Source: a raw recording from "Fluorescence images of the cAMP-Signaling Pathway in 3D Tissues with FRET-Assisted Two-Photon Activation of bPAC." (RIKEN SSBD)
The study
The authors built 2pabPAC, the light-activated adenylyl cyclase bPAC fused to mTFP1, a two-photon antenna meant to pass energy to bPAC by FRET. They test it in MDCK cysts and mouse liver, reading PKA activity with the sensor Booster-PKA.

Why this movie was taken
It is one of several cyst recordings; others lack 2pabPAC as controls. This live MDCK (dog kidney) cyst carries sensor and 2pabPAC. Left: sensor brightness (grey). Right: smoothed acceptor/donor ratio over the baseline median, shaded by brightness; blue 0.80 through cyan, green and yellow to red 1.35 or more; higher means more PKA activity. Channel identity is inferred. Two-photon imaging at 1040 nm, mean of 5 central planes 2 µm apart, 0.166 µm/pixel after enlargement. 37 frames, 20 s apart within runs: 5 baseline (0-80 s), 20 after local two-photon stimulation of 3 cells, per file name (147-527 s), 10 after whole-field one-photon light, probably blue (574-754 s). Black frames 6 and 27 mark pauses, when light was presumably given; exact times, doses and targets are unknown. No motion or bleaching correction, so the ratio may drift.

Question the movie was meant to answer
Does PKA activity change after local or whole-field light, and if so where and when?

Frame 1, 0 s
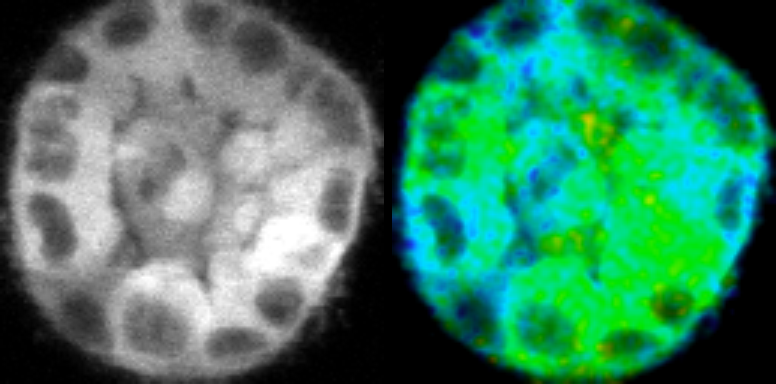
This is a ball of MDCK epithelial cells expressing a light-driven cAMP source and a PKA reporter. When excited, bPAC converts ATP to cAMP, which binds PKA's regulatory subunits and frees the catalytic subunits. Active PKA then phosphorylates Booster-PKA and raises its ratio, while phosphodiesterases and phosphatases pull the signal back down. In MDCK cysts generally, this pathway drives chloride and fluid secretion into the lumen. The experiment asks whether exciting the mTFP1 antenna in three cells raises PKA activity only there, or whether neighbours respond too, for instance through cAMP crossing gap junctions.

Nuclei ring the cyst near its outer, basal edge, and they look dark because the sensor is mostly cytoplasmic. The middle holds sensor-bearing material split by narrow dark clefts, so any lumen here is probably narrow or partly filled with cells. Cells differ markedly in sensor brightness, most likely from uneven expression.

PKA activity appears to be at rest: ratios sit near the baseline median across the cyst, slightly higher in the bright lower-right cells than along the left flank and upper cells. That mosaic could be real differences in basal PKA tone or an expression effect. Speckle in the dim nuclei is probably noise.

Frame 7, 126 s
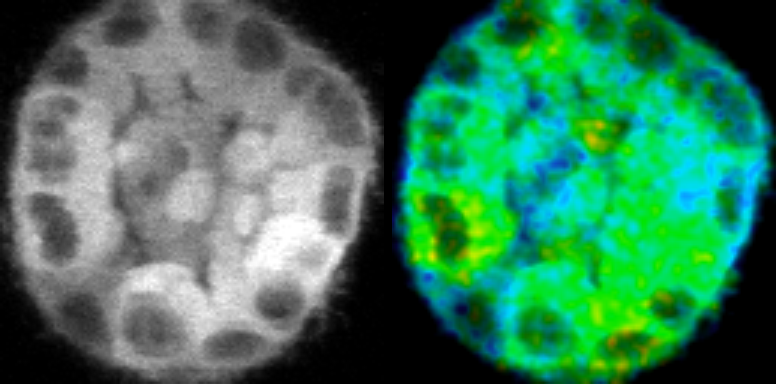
PKA activity has risen in separate parts of the epithelium, as expected if two-photon light made bPAC produce cAMP in the three chosen cells. The left-flank cell with the kidney-shaped nucleus responds most clearly: its ratio was among the lowest through 84 s, then climbed well above baseline across its cytoplasm by the first frame after the pause. Smaller rises appear in a cell at the top and around the flattened nucleus at the bottom, so these three are probably the targets.

The steady baseline suggests that 1040 nm imaging alone does not noticeably drive bPAC. The regional mosaic also persisted, as did the high central patch, which is therefore not a response.

The cells flanking the left responder stay near baseline, so any cAMP crossing junctions has not yet raised their PKA activity detectably. Light-induced bleaching of the sensor donor could also raise the ratio; a later decline would favour reversible PKA signalling.

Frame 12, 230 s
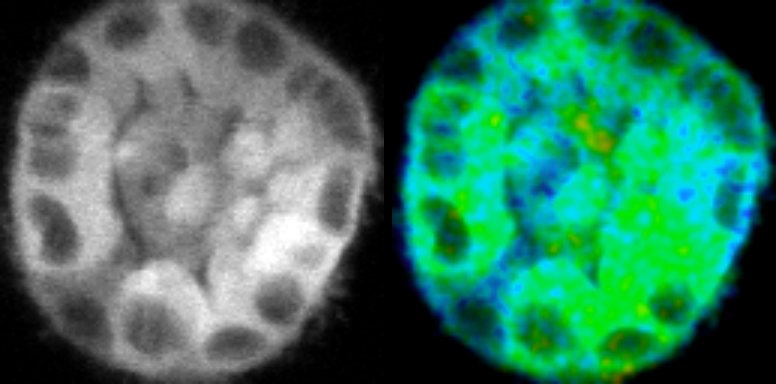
PKA signalling in the responding cells is now switching off, but it is only about halfway back to rest. Relative to unstimulated cells, the left-flank cell was about 16% above its own resting ratio at 126 s and is still about 7% above it at 230 s. It looks like the cell above only because that neighbour rests at a higher ratio. The top and bottom responders started smaller, yet fall at a similar pace, leaving roughly 40-50% of their rises; the bottom signal is noisier.

This return weakens the bleaching explanation, because donor bleached throughout a cell would not be replaced in under two minutes. The left and top cells' sensor had also dimmed by about 5% relative to the rest and is brightening again, as expected if FRET had quenched the donor. More likely, bPAC has relaxed to its dark state (time constant about 10 s in frog oocytes, PMC8522238), so phosphodiesterases clear the remaining cAMP, PKA re-forms its inactive holoenzyme and phosphatases dephosphorylate the sensor. The movie cannot show which step sets the pace.

The left responder's neighbours show no sustained rise as it declines. Any cAMP leaving through junctions was probably too dilute or too quickly degraded to activate their PKA detectably. Patchy high ratios in the responder's dim nucleus are too noisy to show prolonged nuclear PKA activity.

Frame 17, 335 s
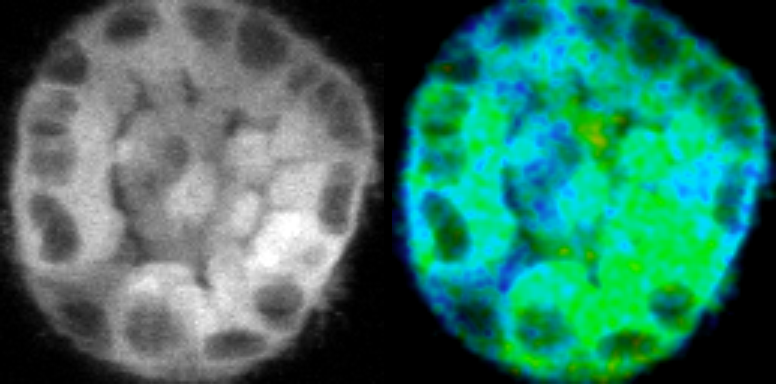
PKA activity is still settling toward rest, and no second wave of signalling follows the stimulation. The left-flank responder loses about half of what remained at 230 s and keeps roughly a fifth of its first rise; it blends with the cells beside it although its own resting ratio is lower. The top responder keeps less, and noise makes the bottom cell's end point hard to time. A fall this smooth, halving about every 80 s in the left cell, fits bPAC having stopped making appreciable cAMP, leaving phosphodiesterases and phosphatases to return the sensor to its basal state.

No rise spreads outward from the responders: the cells around the left one stay within about 1-2% of their resting ratio once the slow drift is removed. A delayed PKA response in neighbours therefore looks less likely, whether through junctional cAMP or through secreted prostaglandin E2, which spreads PKA activation between MDCK cells in flat culture (PMC10945702). The old mosaic remains: the bright lower-right cell stays higher than the cell above it, with a fairly sharp step where they meet. That fits differences set cell by cell, in PKA tone or expression, rather than a cAMP gradient. The gradual small decline across unstimulated cells is probably drift, because cysts without 2pabPAC show it too.

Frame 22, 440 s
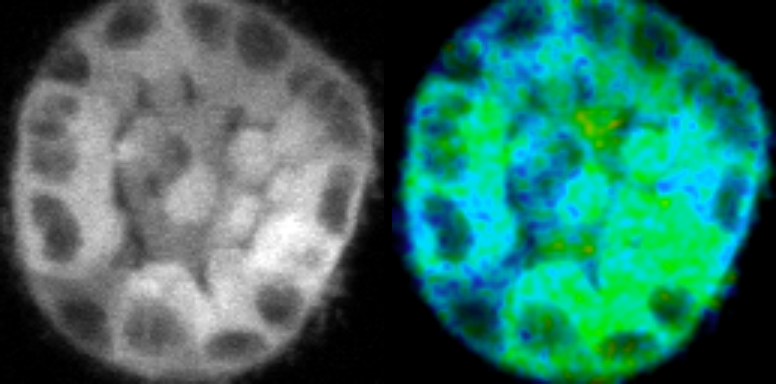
PKA signalling stays near rest, and the left-flank responder completes a slow tail of recovery. Its cytoplasm drifts slightly lower, most clearly from 398 s, and now sits a little below the cell above it, much as before stimulation, when it was among the lowest cells. The small size of this drop leaves room for ratio drift, but the neighbour above does not fall with it. Phosphatases are therefore probably still removing the last phosphate from the sensor after most of the cAMP has gone. The return to its original rank also argues further against lasting donor bleaching.

No neighbour shows a sustained rise five minutes after the pause, so the PKA response remained local as far as this sensor can detect. The bright lower-right cells and the high central patch keep their old ratios. High specks around the flattened bottom nucleus come and go, so they do not show renewed activity.

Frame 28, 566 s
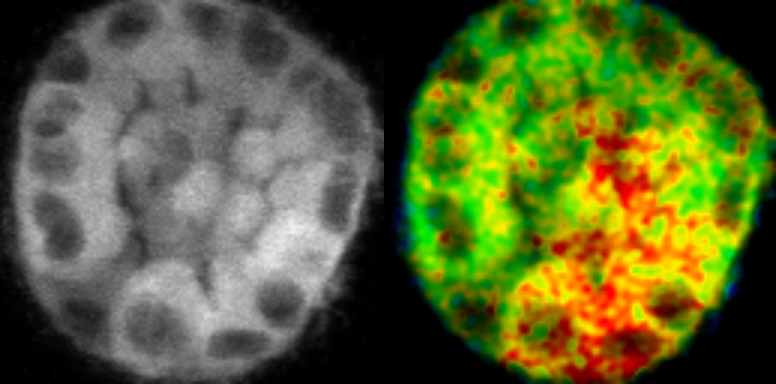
PKA has now switched on across the whole cyst, as expected if whole-field light excited bPAC directly in nearly every cell. PKA activity stayed near rest through 524 s, then the ratio was about 0.2 higher in all regions by the first frame after the second pause. Cysts without 2pabPAC show no such rise under the same protocol, which ties it to the light-activated cyclase. The onset falls inside that gap, so its speed and any spread between cells cannot be seen.

The former neighbours of the left-flank responder now rise along with it. Their sensor and PKA pathway therefore work, which supports the earlier conclusion that little active cAMP reached them from the targeted cells.

The response is uneven: the bottom and right-central regions rise most, the left and upper cells less. Regions largely keep their resting rank, but a high resting ratio does not predict a larger rise; the right-flank cell starts among the lowest and climbs as much as the bright lower-right cell. Cells may therefore differ in bPAC level or phosphodiesterase activity independently of their resting PKA tone. The sensor also dims by about a tenth throughout the cyst. Control cysts dim by only about 1% across the same pause, so donor quenching by FRET explains this better than bleaching by the light.

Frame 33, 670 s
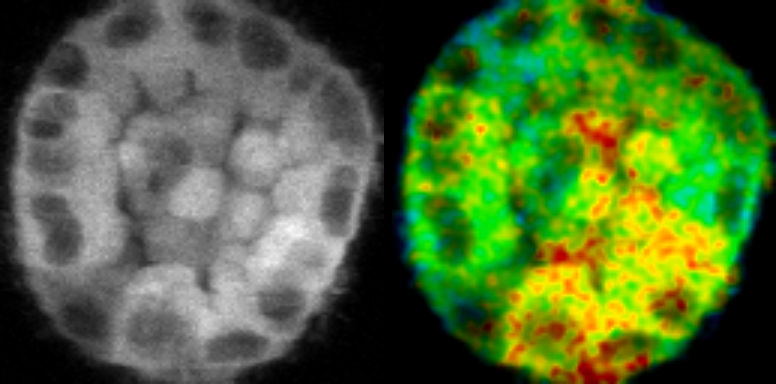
PKA signalling is now switching off across the cyst, but each cell does so at its own pace. Activity holds high through 586 s, then the right-flank cell above the bright lower-right cells falls first, from about 607 s. Upper-left cells follow closely, clearly so from 628 s, and part of the central mass declines too. By 670 s the right-flank and upper-left cells have lost only about 40-45% of their rise. The right-flank cell looks nearly recovered because its own resting ratio lies below the cyst median. The cyst as a whole still holds about four fifths of its rise, the left-flank cells about 80-90%, and the bright lower-right cell about nine tenths.

This staggered decline favours reversible signalling over donor bleaching as the main cause of the rise, as does the slight brightening of the sensor since 566 s. A sharp step separates the right-flank cell from its slow neighbour. Some of it was there at rest, but it has grown from about 0.09 to 0.15, so junctional exchange is not evening out PKA activity. Cells probably differ in bPAC dose, phosphodiesterase or phosphatase activity; sensor saturation could also prolong the strongest responses.

The central cells look rounder and more sharply outlined, but a small focus shift could explain this, so it is not evidence of fluid secretion.

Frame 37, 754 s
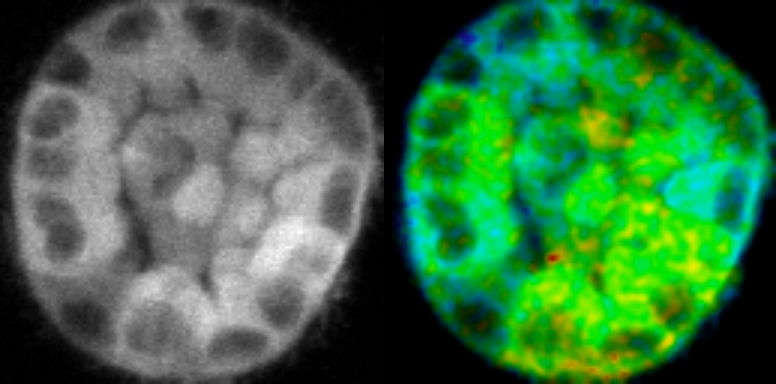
PKA signalling keeps winding down throughout the cyst, but the movie ends before recovery is complete. At 754 s about 40% of the whole-field rise remains across the cyst. The right-flank cell, first to decline, crosses the baseline median yet keeps about a quarter of its own rise; upper-left cells keep about a third. The lower-right and bottom cells fall steadily from 670 to 754 s and remain above the rest, with a sharp step at the right-flank cell's border. The left-flank responder again drops below the cells above it, so its resting rank is returning.

The whole-field response outlasts the local one even within the same cell. The left-flank responder lost half its rise about 80 s after the first frame following local light, but needed about 150 s after whole-field light, although the two rises were similar in size. More bPAC excitation, leaving more cAMP to clear while PKA or the sensor was near its ceiling, is a likely reason; unequal delays after the light could also contribute. The sensor has brightened by about 4% since 566 s, whereas controls continue to dim. Together with the fall in every region, this argues strongly that donor bleaching was not the main cause of the rise.

The central cells' rounded outlines soften slightly without visible lumen widening, so secretion remains unsupported. Overall, PKA activation appears local after targeted light, cyst-wide after whole-field light, and reversible, with the second recovery still under way.

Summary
In this MDCK cyst, excited bPAC makes cAMP, which frees PKA's catalytic subunits to phosphorylate Booster-PKA. Phosphodiesterases, PKA holoenzyme reassembly and phosphatases should reverse the signal. PKA activity stayed near rest from 0-84 s, with stable differences between cells. By 126 s, after the first pause, it had risen by about 16% in one left-flank cell, 12% in a top cell and 7% in a bottom cell. About half of this remained at 230 s and a fifth of the left-flank rise at 335 s; that cell regained its low resting rank by about 440 s, while its neighbours showed no sustained rise. After the second pause, PKA activity was high across the cyst by 566 s, with the largest rises in the bottom and right-central regions. Decline began at about 607 s in one right-flank cell and proceeded unevenly. At 754 s about 40% of the rise still remained overall, less in the right-flank cell and more in the lower-right cells. Lumen widening was not visible, so the movie gives no evidence of secretion.

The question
Yes: PKA activity changes after both stimuli, locally after two-photon light and cyst-wide after whole-field light. The whole-field rise is clear (524 versus 566 s), as is its incomplete decline (607-754 s). The local rise is clear in the left-flank and top cells (84 versus 126 s by frame number; 80 versus 147 s by the stated run times) and weaker at the bottom. The three responders decline with similar half-times of about 65-80 s. They are probably the chosen cells: two companion 2pabPAC cysts also show three separate responders, but target positions are not given. Two control cysts without 2pabPAC show neither response, so bPAC is the likely cause. Bleaching is unlikely: the sensor dims as the ratio rises and brightens again as it falls, while controls only dim slowly. Both onsets fall within the pauses, so how fast PKA switches on remains unknown. A downward drift of a few percent, also present in controls, limits claims about small changes.

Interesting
1. The right-flank cell declines first after whole-field light, and its ratio step against its slow neighbour grows from about 0.09 at rest to 0.15 (628-670 s). Cells may differ in phosphodiesterase or phosphatase activity, with little effective cAMP exchange between them. The step is clear, its cause uncertain. Test with a cAMP sensor, phosphodiesterase inhibitors, and gap-junction block with dye-coupling checks.

2. The lower-right cells have higher resting ratios and recover slowly, but their rise is only about average, and resting ratio does not predict rise across regions. More bPAC with dark activity, which raises resting Booster-PKA signal in neurons (PMC8522238), is therefore not a full explanation; higher PKA tone or sensor effects remain possible. Confidence in the pattern is moderate, in the cause low. Measure mTFP1 per cell, inhibit PKA at rest, and use a phosphorylation-dead sensor.

3. Sensor-bearing, rounded cells appear to occupy the centre, and this region responds to whole-field light. In a companion cyst with an open lumen, a round body inside it responds little, so the central material here is more likely living cytoplasm than shed debris. Lumen formation may be incomplete. Confidence is moderate, because few planes were averaged. Test with full z-stacks, podocalyxin and caspase-3 staining.

